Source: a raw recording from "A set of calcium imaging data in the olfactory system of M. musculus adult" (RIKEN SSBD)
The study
In vivo two-photon GCaMP imaging of sensory neurons in the epithelium, their axon terminals in olfactory bulb glomeruli, and mitral/tufted cells, comparing activity during nasal airflow and during odors at several dilutions.

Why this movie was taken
It is one of many recordings in that collection; the name suggests field of view 1, trial 3. It shows mitral/tufted cells (dendrites in glomeruli, inferred) expressing GCaMP3 in a living, tracheotomized mouse under artificial sniffing, one cycle per 0.6 s (inferred). The odor is 'Hex' (hexanoic acid or hexanal) at 1:100, read from the file label, for 12 s. Onset near 55 s is inferred from signal timing in sampled trials, not recorded. Both panels show the same 223 x 24 µm strip, 0.66 µm per pixel. Top: fluorescence in gray, lightly smoothed. Bottom: dF/F against the 48-53 s mean, blurred by 4 µm; black no change, red +30%, yellow +80%, white +150% or more, blue -25%, cyan -50%. The 305 frames, 0.092 s apart and each the mean of 3 scans, cover 48.0-75.8 s of an 81 s recording. Detector offset, motion and bleaching are uncorrected. No stimulus or breathing trace is supplied.

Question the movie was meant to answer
Does mitral/tufted fluorescence change around the odor exposure under artificial sniffing, and if so where, when and in which direction?

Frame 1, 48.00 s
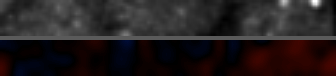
Mitral and tufted cells are the output neurons of the olfactory bulb. Each typically sends an apical dendrite into one glomerulus, where its tuft receives glutamate from sensory axons that share one odorant receptor, while periglomerular and short-axon cells supply inhibition. GCaMP3 reports calcium entering these dendrites during spikes and synaptic input, so inhibition can appear as a fall only where resting calcium is already raised. Nasal airflow alone can drive sensory neurons, partly through their mechanosensitivity, so artificial sniffing every 0.6 s may sustain a rhythmic baseline. The experiment will test what hexanoic acid or hexanal adds to or subtracts from it.

The dendrites are now probably at this pre-odor baseline, about 7 s before the inferred onset. Mottled neuropil, probably dendritic tufts, is interrupted by darker gaps that may be glomerular borders or vessels; the few compact bright profiles could be somata or thick dendrites cut across. Most of the strip lies close to its 48-53 s mean, with weak patches above and below. The neuropil around the two brightest profiles is modestly and more coherently raised, perhaps from one phase of the sniff cycle or spontaneous activity, but a single frame cannot separate these from slight movement or bleaching.

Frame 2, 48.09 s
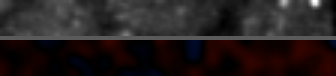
The mitral and tufted dendrites show no clear calcium event over this 0.09 s, about one-sixth of a sniff cycle, and remain at what is probably their airflow-driven baseline. The weak patches above and below the mean largely rearrange between the two frames. In other preparations GCaMP3 fluorescence takes hundreds of milliseconds to decay, so a real calcium rise in a tuft should carry over into the next frame. Patches that vanish this quickly are therefore more likely photon noise or slight tissue movement than excitation or inhibition.

The neuropil around the two brightest profiles stays slightly raised, though more weakly. That persistence would fit a small calcium signal decaying after a sniff or spontaneous spikes, but bleaching or drift since the start of the reference period could do the same. A sniff-locked signal would have to return about every six or seven frames.

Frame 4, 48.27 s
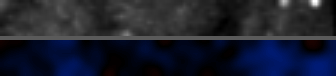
The mitral and tufted dendrites dip slightly below their baseline in two stretches of the strip, probably the falling phase of a small airflow-driven calcium rhythm. The neuropil beside the brightest profiles passes from weakly raised to roughly 8-10% below the mean in 0.18 s. The neuropil at the opposite end begins to fall in the same frame but goes below its mean sooner, because it started there; it is now about 5% low. The middle stretch changes by only about 2%. If each sniff briefly excites the tufts, calcium would be cleared between sniffs, and the mean includes the peaks, so a trough would read as negative without active inhibition.

The fall is quick but within the indicator's reach, since isolated GCaMP3 releases calcium with a half-time near 0.13 s at body temperature [PMC4630588]. A slight focal shift with heartbeat or breathing remains possible. A drop in detector offset should fractionally dim the dark gap most, yet that gap barely changes. The quick reversal also makes bleaching a poor explanation for the earlier raised patch. Sniff coupling predicts recovery, then another dip near 48.9 s.

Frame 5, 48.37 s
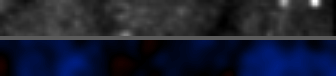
The mitral and tufted dendrites stay in the shallow trough instead of recovering, as expected if calcium is still low between two airflow-driven excitations. The neuropil around the two brightest profiles remains roughly 10% below its mean, and the dip spreads slightly at the opposite end, while the middle stretch stays mostly near baseline. Because the same territories stay low for a second frame, photon noise is now a less likely cause. Tufts of different glomeruli could differ this way if their sensory inputs respond unequally to airflow, though glomerular borders are not resolved here.

The brightest profile itself stays close to its mean and the dark gap changes little. That argues mildly against a large sideways shift or a common offset, but a small focal movement could still dim the neuropil. Active inhibition is not needed to explain so small a fall, and the sniff interpretation still awaits a recovery and a repeat.

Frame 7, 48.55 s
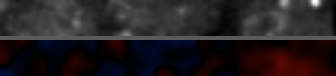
The mitral and tufted dendrites around the two brightest profiles leave the trough, probably because calcium enters them again with the next airflow-driven input. Their neuropil climbs in steps from about 10% below its mean, through near baseline, to 6-8% above it within 0.18 s. This is the recovery the sniff idea predicted, about 0.55 s after the same territory was first seen raised. One such return fits a 0.6 s cycle but does not establish it.

The rise is strongest in processes curving around a dark centre about 10 µm wide, possibly an unlabelled cell body or a small vessel. The brightest profile hardly changes. The opposite end rises too, from about 7% below its mean back to baseline, roughly half the climb of its partner, and the middle shows no coherent rise, so airflow may drive these tufts unequally. The processes also look sharper in both flanks as they brighten, but those in the middle do not, which speaks against a focal shift of the whole strip. A local axial movement of the flanks remains possible. Another dip near 48.9 s would support rhythmic drive, though sniff-locked motion could repeat too.

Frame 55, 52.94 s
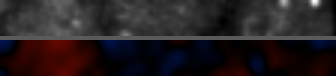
The mitral and tufted dendrites are still in their pre-odor state, and both flanking territories carry a small, regular calcium rhythm, probably one burst of airflow-driven input per sniff. Around the brightest profiles the signal has returned every 0.60 s since 48.55 s, peaking 5-10% above the mean and falling 7-10% below it, and the dip predicted near 48.9 s arrived. There has been no sustained rise or fall. In the latest cycle this territory is lowest near 52.5 s and raised from 52.76 to 52.85 s before fading.

The opposite territory follows the same beat more weakly, by about 5% either way, and lags by roughly 50 ms; it is still raised by about 7% on average, more at its core. It is therefore both weaker and slightly later. In other work, the inhalation-linked inputs to mitral and tufted tufts in different glomeruli spread over a similar range of latencies [PMC8059884], which could explain this delay. The middle stretch and its compact edge profile show no clear rhythm.

Sideways displacement within the cycle is about 0.1 µm and follows the rhythm only weakly, and the middle structures do not blur with it. That makes tissue movement a less likely cause, though uneven axial motion, or sniff-locked blood flow, is not excluded.

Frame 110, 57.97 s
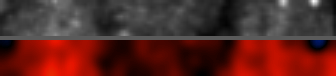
The odor has probably arrived, and the mitral and tufted dendrites in two separate territories are strongly excited. In the territory opposite the brightest profiles, calcium signal jumps from about +7% to +60% between 54.86 and 55.13 s; the neuropil around those profiles climbs less, to about +25% by 55.22 s. This fits the inferred onset. Afterwards each sniff adds a pulse to a raised floor. The opposite territory peaks near +60% for three sniffs and then weakens, to peaks of about +46% and troughs of about +21% by 57.6-57.9 s. Its partner instead builds up, to peaks near +36% and troughs near +13%. The sniff swing has grown about 1.5-fold around the brightest profiles and more than doubled opposite. Probably each sniff delivers a burst of receptor glutamate, and calcium does not fully clear between bursts.

The small lag of the opposite territory disappears at onset, when the two beat in step or the opposite one leads, so strong input probably advances its response. By 57.97 s it again rises slightly later.

The middle stretch gains only 5-7%, no more than the dark gap, so scattered light from its neighbours could account for it. The brightest profile dims on one side and brightens on the other as the tissue slides about 0.6 µm, which points to movement rather than inhibition. So small a slide cannot explain the selective rises.

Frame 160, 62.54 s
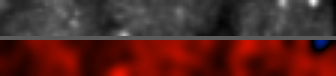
The flanking tufts keep their sniff-locked rhythm, but their odor response shrinks unevenly, probably while odor is still arriving. In the territory opposite the brightest profiles, peaks fall from about +42% to +20% and troughs from about +20% to +4% since 57.97 s. The neuropil around those profiles holds near +33-35% until about 61 s and then weakens only to peaks near +28% and troughs near +8%; it again rises roughly half a frame to a frame earlier. In other work, prolonged odor weakens glomerular responses through sensory neuron adaptation [PMC4585128], and mitral and tufted cells adapt more than their inputs [PMC8474650]. Presynaptic or periglomerular inhibition could contribute here too.

The middle stretch has instead begun its own rise, from about +5% until 59 s to about +12% near 61 s and +13-20% now, clearly above what the dark gap shows. It pulses weakly with the sniffs but in the opposite phase: it is near +18% at 62.1 s, when both neighbours are lowest, and drops to about +13% as they peak. This is probably a slowly recruited glomerulus with a late sniff phase, though inhibition timed by the neighbours would look similar. Its compact edge profile also brightens.

The brightest profile stays dim on one side and bright on the other, with the tissue displaced by about 1 µm, so movement explains it and sustained suppression need not be invoked.

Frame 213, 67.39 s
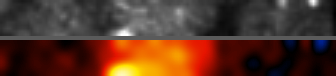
The middle glomerulus takes over, first by a gradual climb and then by an abrupt step. Its tufts rise from about +16% at 62.54 s to +23% near 64 s and about +30% by 66.5 s, then from +27% at 66.84 s to +42% at 67.11 s and +55% at 67.39 s. A compact profile at this territory's edge, probably a tufted cell body or thick dendrite, brightens most, to about +45% by 64.5 s and as much as +130% now. During the climb the middle keeps a small sniff rhythm nearly opposite in phase to its neighbours, so it shows both slow recruitment and a late sniff phase. Structures stay within about 1 µm of their places, which argues against focal drift.

The flanks are still being driven at each sniff. Their floor has returned close to baseline, but their latest peaks, near 67.1-67.2 s, reach about +20% and +25%, well above the pre-odor peaks; they are low at 67.39 s because this is a trough.

The sharp borders, about 70 µm apart, suggest one glomerulus whose output cells share receptor input. In other work, some glomeruli receive slowly facilitating glutamate during repeated inhalations, hexanoic acid giving one example, and mitral and tufted calcium follows it [PMC8059884]. That could explain the climb. The step begins about 12 s after the response began, close to the inferred odor offset, so it could reflect release from inhibition, but a late surge of input would look the same.

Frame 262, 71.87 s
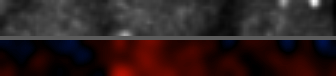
The middle glomerulus's tufts reach their strongest excitation and then wind down, while the flanks return to a weak airflow-driven rhythm. The middle signal peaks near +76% at about 68.1 s, with its compact edge profile close to +145%, then falls to about +40% by 69.5 s and +10% by 71.87 s, the compact profile to about +20-25%. The fall is not smooth: pulses at about 68.1, 68.7, 69.2 and 69.9 s mark successive sniffs and come near the moments when the neuropil around the brightest profiles is lowest. The middle is therefore sniff-driven in a late or opposite phase, on top of its slow decay. GCaMP3 clears within about a second, so calcium probably kept entering for seconds after the inferred offset. In other work, some glomeruli show glutamate input that returns slowly after odor ends [PMC8059884].

The territory around the brightest profiles also keeps enlarged peaks, about +25% until 68.3 s and then +17% near 69.5 s, before settling to about +4% by 71.8 s. This favors odor lingering in the nose for about two seconds. The opposite territory has lost its excess by about 68 s and now lags its partner by more than 100 ms. By 71.6 s both dip only 6-7%, much like their pre-odor troughs, so post-odor inhibition is not needed. The brightest profile regains most of its brightness as the tissue slides back, which again points to movement rather than suppression.

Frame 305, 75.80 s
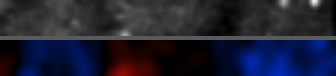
The tufts in both flanking territories sink gradually below their pre-odor mean and finally stay there throughout a sniff cycle. Around the brightest profiles the peaks fall from about +4% near 71.8 s to -7% near 75.4 s, and the troughs from about -7 to -14%, with small spots about 20% low at 75.25 s. The opposite territory ends 5-9% low. The sniff swing is also smaller than before odor, about 5% instead of 7% around the brightest profiles and about 2% instead of 5% opposite.

Weaker airflow drive from desensitized sensory neurons, or lingering local inhibition, could lower these tufts, as could a change in airflow itself. In other work, suppressed calcium in mitral and tufted tufts nearly always comes with a fall in their glutamate input [PMC8059884], which favors weaker drive. The dark gap stays near its mean, so a common offset is unlikely, but the brightest profile itself dims by roughly 10% at the very end, so focal drift or bleaching may add to the fall.

The middle glomerulus has nearly finished decaying, to about +4% on average, with about +15-20% left at its compact profile. Overall, the flanks were excited early and transiently, the middle late and longer, and a drop below baseline appears only after the inferred offset.

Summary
Mitral and tufted dendrites receive glutamate from sensory axons in glomeruli, under local inhibition, and GCaMP3 reports the resulting calcium. Before odor (48-54.8 s), two flanking territories repeated a 0.60 s rhythm, probably the artificial sniffs, with swings of about ±7% around the brightest profiles and ±5% in the opposite territory, which lagged by about 50 ms. The middle territory showed no clear rhythm.

At 54.9-55.1 s both flanks were suddenly excited. The opposite territory reached about +60% at once and then weakened; its partner built up to about +36% by 57.5 s and held near there until about 61 s. The rhythm grew and rode on a raised floor. The decline is probably receptor adaptation or inhibition.

The middle territory, probably one glomerulus, behaved differently. Beyond a 5-7% change no larger than that of the dark gap, it rose only from about 59.5 s, to about +30% by 66.5 s. It then stepped up from 66.9 s to a peak near +76% at 68.1 s and decayed over several seconds. Its sniff rhythm was small during odor and nearly opposite in phase to the flanks. At 75.3-75.8 s the flanks lay below baseline while the middle was still slightly raised.

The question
Largely answered for where, when and in which direction. Both flanks rise at 54.9-55.1 s. The opposite territory has lost its excess by about 68 s, whereas its partner still peaks near +25% at 68.3 s and settles by about 71 s. The middle rises from about 59.5 s and peaks at 68.1 s, with its compact profile near +145%. The flanks end about 5-14% below the mean at 75.3-75.8 s, with peaks as well as troughs lowered. The percentages include the detector offset, so true fractional changes are larger.

The increases are convincing: structures stay within about 1 µm, and three repeat trials of the same field show the same onset within about 0.3 s, the same order of territories and a middle peak at 68.3-68.4 s. The final decrease is less secure in this trial, where the brightest profile also dims, but the repeats end 8-13% low in the territory around the brightest profiles despite nearly flat baselines there before odor. Without a stimulus or breathing trace or a blank trial, odor causation, exact latency and true sniff phase remain inferred.

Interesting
1. The middle territory's step begins about 12 s after the response starts, close to the inferred odor offset, and recurs near 67 s in all repeats. It could mark release from inhibition or a late input surge. I am confident of the step, but not of its link to offset. In other work, slowly facilitating glutamate input is seen in some glomeruli, for example with hexanoic acid [PMC8059884], which could explain the earlier climb but not obviously the step. Varying odor duration with a recorded valve signal would test it; imaging the sensory terminals would separate input from local circuitry.

2. The middle territory grows as its flanks weaken, and within each sniff it tends to be strongest when they are lowest, in this trial and the repeats. Interglomerular inhibition could produce this, but so could a later input phase and independent receptor kinetics. I am fairly confident of the opposition and not of its cause. Blocking GABA receptors locally, or silencing short-axon cells, should disrupt it if it is circuit-made.

3. The lag between the flanks is not fixed. It is about 50 ms before odor, disappears at odor onset, returns as the response adapts and exceeds 100 ms after odor; the repeats show the same sequence. Stronger input may advance the opposite territory's response, and weaker input delay it. Confidence is moderate, since the lag is about one frame or less at most times and uneven movement is not excluded. Faster imaging with recorded airflow, a motion-reporting fluorophore and several concentrations would test whether latency follows input strength.

